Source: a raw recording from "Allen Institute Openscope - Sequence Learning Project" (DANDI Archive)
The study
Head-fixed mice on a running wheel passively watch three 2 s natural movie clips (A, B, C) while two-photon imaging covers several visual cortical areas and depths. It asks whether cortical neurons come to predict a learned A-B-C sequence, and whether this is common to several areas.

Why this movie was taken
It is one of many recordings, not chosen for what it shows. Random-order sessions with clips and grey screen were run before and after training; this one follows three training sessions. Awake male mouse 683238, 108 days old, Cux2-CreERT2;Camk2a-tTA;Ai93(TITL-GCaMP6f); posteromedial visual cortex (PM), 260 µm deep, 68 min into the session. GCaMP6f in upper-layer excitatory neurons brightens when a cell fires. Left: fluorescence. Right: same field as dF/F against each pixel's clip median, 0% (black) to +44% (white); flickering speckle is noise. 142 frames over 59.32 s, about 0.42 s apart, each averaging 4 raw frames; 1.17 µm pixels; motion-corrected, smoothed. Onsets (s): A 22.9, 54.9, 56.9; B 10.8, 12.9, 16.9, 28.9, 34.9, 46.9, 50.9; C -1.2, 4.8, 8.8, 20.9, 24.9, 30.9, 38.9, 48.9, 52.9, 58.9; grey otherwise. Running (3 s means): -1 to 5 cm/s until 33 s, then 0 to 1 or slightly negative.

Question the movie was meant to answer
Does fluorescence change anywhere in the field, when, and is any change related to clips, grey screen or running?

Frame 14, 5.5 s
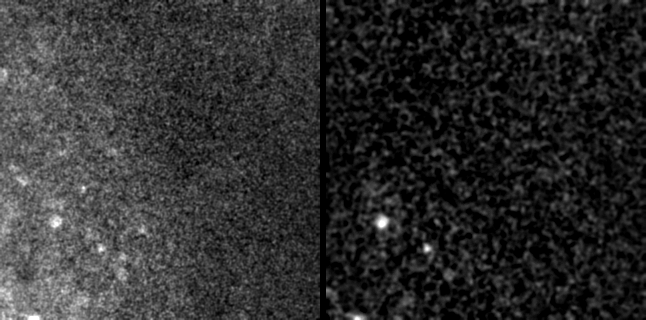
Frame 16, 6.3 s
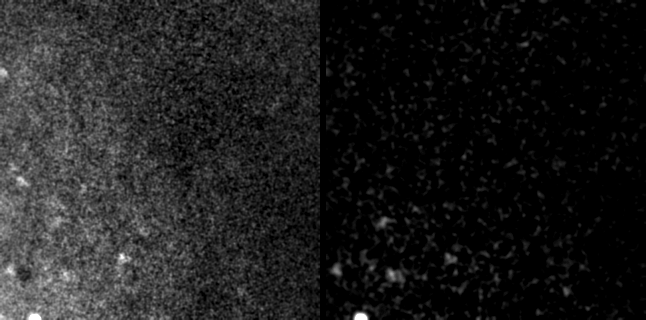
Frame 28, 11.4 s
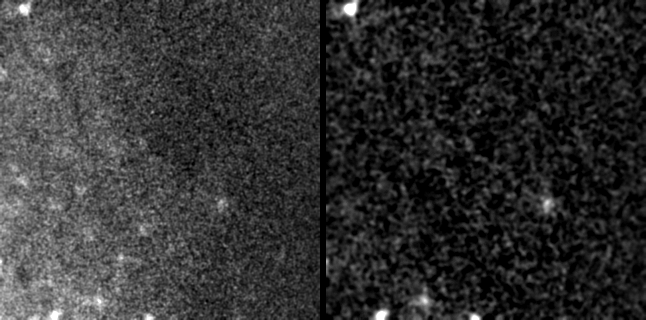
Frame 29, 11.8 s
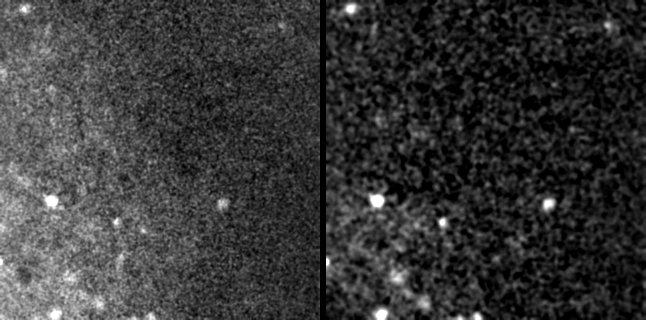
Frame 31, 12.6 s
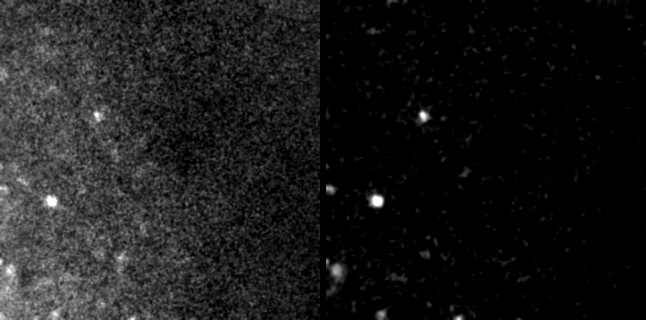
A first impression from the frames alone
The same four-cell constellation lights twice, 42 s apart, after the lower cell bursts in grey. Seen: at 5.0 s (0.2 s into C) and at 47.1 s (0.2 s into B), the same four positions are raised together. Each time, one of the four, the lower cell, had burst strongly in the preceding grey (3.4-3.8 s and 46.3-46.7 s). These two episodes close the only grey gaps in the recording longer than 2 s (4 s and 6 s). The following clips differ, so clip identity does not explain the repeat. The notes linked two of the cells and, separately, the lower cell, but not the whole group. Inference: a spontaneously reactivated upper-layer ensemble, recruited when a clip breaks a long blank, through release from adaptation, an arousal change or an internal sequence. Established: co-active ensembles recur spontaneously and during stimulation in mouse visual cortex. Limits: two episodes, lags of roughly 1.5 s and 0.5 s, faint members, and a group chosen after viewing.

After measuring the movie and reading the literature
Same four brain cells brighten together twice
In one minute of recording from a mouse's visual cortex, the same four nerve cells brightened within about two seconds of each other on two occasions 42 seconds apart, each time starting with the same cell while the screen was blank, but two events are too few to tell a real cell group from coincidence.

Upper-layer cells in visual cortex often fire in recurring groups. The first reader saw four PM cells light together twice, 42 s apart, each time after one of them burst in grey, and proposed an ensemble recruited when a clip ends a long blank.

The deciding test cannot be run here: counting what follows lower-cell bursts over the 70 min session. Several tests that could be run went against an ensemble, and they come first. With the lower cell masked, the two episodes are no more alike than the best pair in shifted data (p 0.18-0.46). Corrected for choice of seed cell, three followers give p 0.11 once border profiles are removed, and only 5 of 27 parameter settings gave p below 0.05. Simple vector and count tests are not significant. None of 2 other movies of the field shows the group.

What is seen is clear. After local background subtraction, which removes a field-wide flicker locked to clips, all 4 cells rise in 2 of 2 episodes at the same places. The lower cell rises 40% from 2.9 s and 37% from 45.9 s and is otherwise quiet; compact, left and mid follow at 5.0-5.5 s and 46.7-47.5 s. The first mid event is one frame. Landmark profiles do not rise with them, and a shift detector that recovers injected shifts finds none. Taking the lower cell's two bursts as given, the other three follow more than expected (p 0.012 and 0.028; map similarity p at most 0.003), but that cell was picked after viewing.

The proposed trigger is weakened. The lower cell starts 1-2 s before the clip in 2 of 2, and in the second episode mid and compact are rising at or before clip onset (timing uncertain by about 0.4 s through frame averaging). Left and compact also fire near some C onsets, so clip responses may contribute to the first episode. The 2 blanks longer than 2 s show the event and the 6 short ones do not, yet a 4 s blank in an earlier session of the field is followed by nothing in these cells, 17 µm deeper. Running is not shared at 3 s resolution; pupil was unavailable.

I favour, narrowly (50%), an internal event that recruited a loose group twice; chance is 35%. Cause and mechanism are untested. Averaging and smoothing could not create the co-activation, but a 59 s excerpt leaves only two events. Recurrent and transient ensembles are established in awake mouse visual cortex (PMC8376248); only the PM setting and the link to long blanks would be new, and neither is established. No source paper was found.

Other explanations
1. Chance alignment of sparse cells, grouped after viewing (about 35%). For: every test corrected for choice of cell or window, except a few settings, is not significant; 0 of 2 other movies. Against: p 0.012-0.028 for the lower-cell seed without border profiles.

2. Separate clip responses plus coincident lower-cell bursts (about 10%). For: left is active near 3 C onsets (4.8, 24.9, 48.9 s), compact near 2 (4.8, 20.9 s). Against: both miss most other C onsets; lower and mid fire only in the two episodes; lower starts before the clip.

3. Release from adaptation when a clip ends a long blank (about 4%). For: of 8 grey-to-clip transitions, the 2 showing it are the 2 after blanks longer than 2 s (1 in 28 by chance, noticed after viewing). Against: lower starts in grey in 2 of 2; no response after a 4 s blank in rec_16014896.

4. Arousal or running: a possible cause of the best explanation. Running means are 3 cm/s (3-6 s) and -1 cm/s (45-48 s), so not shared at 3 s resolution; pupil not available. Lower-left neuropil rises about 2 SD in both greys and more at other times.

5. Artefact (about 1%). Registration, focus, light leak and contrast are checked by local background subtraction, landmarks and the shift control. Averaging 4 raw frames and smoothing blur onset order by about 0.4 s but cannot make separate cells rise together twice. Excerpting 59 s from about 70 min matters more: it leaves 2 events and hides any lower-cell bursts without followers.

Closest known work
Nearest: PMC8376248 (Pérez-Ortega et al. 2021, opened, passages read). Same: awake mice, layer 2/3 pyramidal cells, two-photon GCaMP, co-active groups recurring in spontaneous and evoked activity, tested by circular shifts; some groups are transient, seen in one session only. Differs: static-screen and grating sessions, many recurrences. Left as possibly new: only the setting (PM, natural clips), a lead cell, and the position around the end of long blanks, none established here.

PMC11015011 (2024, opened, passages read): ensembles with active and inactivated members for gratings, with spontaneous and interstimulus periods; no lead cell or blank-length effect in the passages read.

PMC10849505 (preprint, opened, passages read): sequence training in V1 with gratings; temporally specific activity in grey averaged over many trials. Here there are two sporadic events in PM.

PMC9197391 (not opened; abstract opening): ensemble formation in slices.

Classic reports of intrinsic ensembles recruited by visual stimuli were recalled, but searches did not return them; leads only.

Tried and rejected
- Light leak, motion or focus as cause: rejected.
- A neuropil wave in both greys: visible in raw difference maps, only about 2 SD after removing the field-wide signal and larger at other times; not claimed.
- Fixed lag: rejected; compact follows lower's onset by 2.1 s, then 0.8 s.
- A general response to the first clip after grey: rejected, 2 of 8 transitions.
- Repeat in the same field on other days: 0 of 2.
- Ensemble significance without choosing cells: not significant once the lower cell is masked.
- A check's four followers: reduced to three when border profiles are removed, p 0.11 corrected.
- A tile-shift null in a check was invalid for the global maximum (windows overlapped across the wrap point) and was rerun correctly in a check.
- My first draft said the other best-matching window pairs are same-clip repeats. 23.1/55.1 s (A) and 24.8/48.8 s (C) are matched in phase; 11.8/16.8 s involves B twice but is not matched in phase.

